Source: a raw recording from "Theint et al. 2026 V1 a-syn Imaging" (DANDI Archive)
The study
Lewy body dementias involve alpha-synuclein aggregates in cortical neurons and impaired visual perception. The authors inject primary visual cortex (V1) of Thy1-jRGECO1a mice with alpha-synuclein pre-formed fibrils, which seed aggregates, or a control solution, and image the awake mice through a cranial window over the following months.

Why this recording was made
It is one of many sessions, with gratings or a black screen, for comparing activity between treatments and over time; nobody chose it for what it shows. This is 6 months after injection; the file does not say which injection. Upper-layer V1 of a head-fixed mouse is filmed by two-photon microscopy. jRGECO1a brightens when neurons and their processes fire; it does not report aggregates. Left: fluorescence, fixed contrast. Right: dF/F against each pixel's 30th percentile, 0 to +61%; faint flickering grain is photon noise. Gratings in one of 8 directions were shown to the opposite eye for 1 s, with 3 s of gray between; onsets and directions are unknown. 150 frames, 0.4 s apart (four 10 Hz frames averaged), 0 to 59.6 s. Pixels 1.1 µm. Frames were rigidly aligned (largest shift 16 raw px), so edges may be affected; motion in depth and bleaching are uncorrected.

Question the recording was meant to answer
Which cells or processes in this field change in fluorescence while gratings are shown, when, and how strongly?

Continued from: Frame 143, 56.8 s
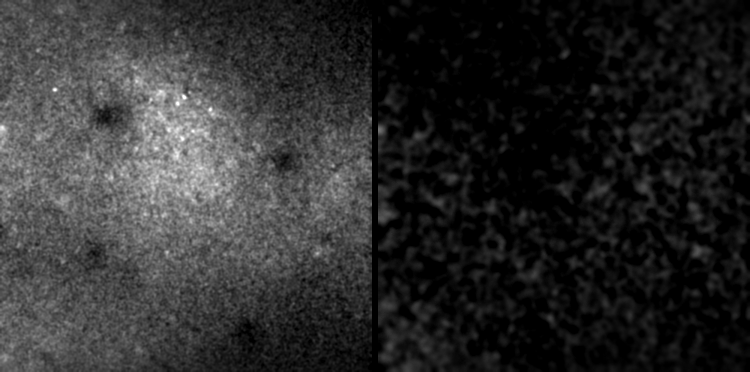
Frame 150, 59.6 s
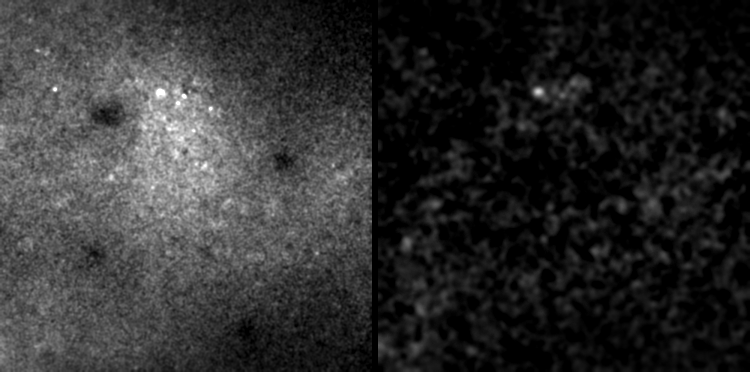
The upper layers end much as they ran, with a few compact elements brightening in turn over neuropil that rises and falls together. At 57.2 s the neuropil rises across most of the field while the soma beside the right-hand vessel, near +49% dF/F, and a short row between the upper-left vessel and the central patch become bright. The central soma rises weakly with them. At 57.6 s the right-hand soma and the row are still up while the neuropil has fallen, so local firing followed by calcium clearance is plausible.

By 58.0 s nearly nothing in the field exceeds baseline, and the low lasts to 58.4 s. The pattern of puncta and vessel gaps is much the same before and during it, as in the earlier troughs, so the neuropil has probably lost its shared input; lost light or blood absorption could add to so uniform a drop. Two central-patch elements are bright at 58.8 s; the upper one is indistinct at 59.2 s, then returns stronger at 59.6 s, as separate bursts seen through a fast sensor could.

The low follows 4.0 s after that at 54.0 s, one grating cycle, and the central soma again fired about a second before it. A grating drive is therefore likely for both, although no onset is recorded to prove it.

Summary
Excitatory neurons in upper-layer V1 fill this field with processes. Spikes admit calcium, jRGECO1a brightens, and clearance dims it with a half-decay of only about 110 to 180 ms in Thy1 lines (PMC6181368), so a burst can come and go within one or two 0.4 s frames. Against neuropil that rises and falls together, compact elements about 10 to 13 µm across, several ring-like and so probably somata, brighten one or a few at a time. A soma in the central patch fires repeatedly (16.8, 20.8, 25.2, 28.8, 32.8 and, more weakly, near 37 s), often with close neighbours. A soma beside the right-hand vessel is bright at 1.2, 7.6, 45.2 and 57.2 s.

The neuropil collapses almost field-wide near 6.8, 14.8, 22.4, 31.6, 34.0, 39.6, 42.4, 46.0, 48.4, 50.8 and 58.0 s. From 10.8 to 14.0 s the whole tissue slid by up to about 9 µm and changed depth, and a smaller disturbance followed at 26.4 to 28 s; brightness there cannot be trusted. Elsewhere the fine texture of the plane is essentially the same in bright and dim frames, so shared neuropil activity explains the swings better than depth motion, with lost light or blood absorption possible additions. Fluorescence drifts down about 10% over the minute, which bleaching or slow drift could cause; no lasting change in activity is established.

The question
Largely answered for when and how strongly, but not for which grating. The neuropil follows a 4.0 s rhythm, exactly the grating cycle: outside the movement, that period fits better than any other between 2.6 and 9 s and explains about a quarter of the variance. On average the neuropil is about 3% above its mean late in the high phase and about 5% below it within the next second. Two other grating recordings, one from this mouse at 3 months, show the same period; a black-screen recording from this mouse does not. In mouse V1, neuropil is known to respond to gratings more reliably than somata and coherently over at least 200 µm (PMC5519560). The central soma keeps the same rhythm, reaching about +33 to +37% dF/F for roughly a second in five consecutive cycles, and elements at the top margin and at the central patch's right edge also favour one phase. Other strong elements, up to about +74%, show no reliable rhythm. Gratings are therefore the likeliest drive, but without onsets the latency, orientation tuning and trial-by-trial assignment cannot be given, and arousal must explain some irregular swings. A treatment effect cannot be judged.

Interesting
1. The ring at 0.0 s and the repeatedly firing central element lie at the same place, so they are probably one soma, with neighbours some 15 to 25 µm away. It fires in successive cycles although directions should vary, so it may be broadly tuned. Moderate confidence. Stimulus timestamps would test its tuning; a z-stack would show whether the neighbours are cells or its dendrite.

2. Sharp upper-left points recur without clear dF/F rises. They could be quiet processes, autofluorescent lipofuscin, or sensor accumulated in lysosomes, known for jRGECO1a, where such puncta co-localize with LAMP-1 and respond less than the soma around them (PMC4846379). I am confident they recur, not of their identity. Imaging a second emission band and LAMP1 staining would separate these.

3. Few somata are visible at rest, yet many soma-sized elements appear when active. Quiet cells may simply be no brighter than the neuropil, or labelled cells may be sparse or lost; the first is my guess, with low confidence. A depth stack and NeuN counts, compared with control-injected mice, would test this.

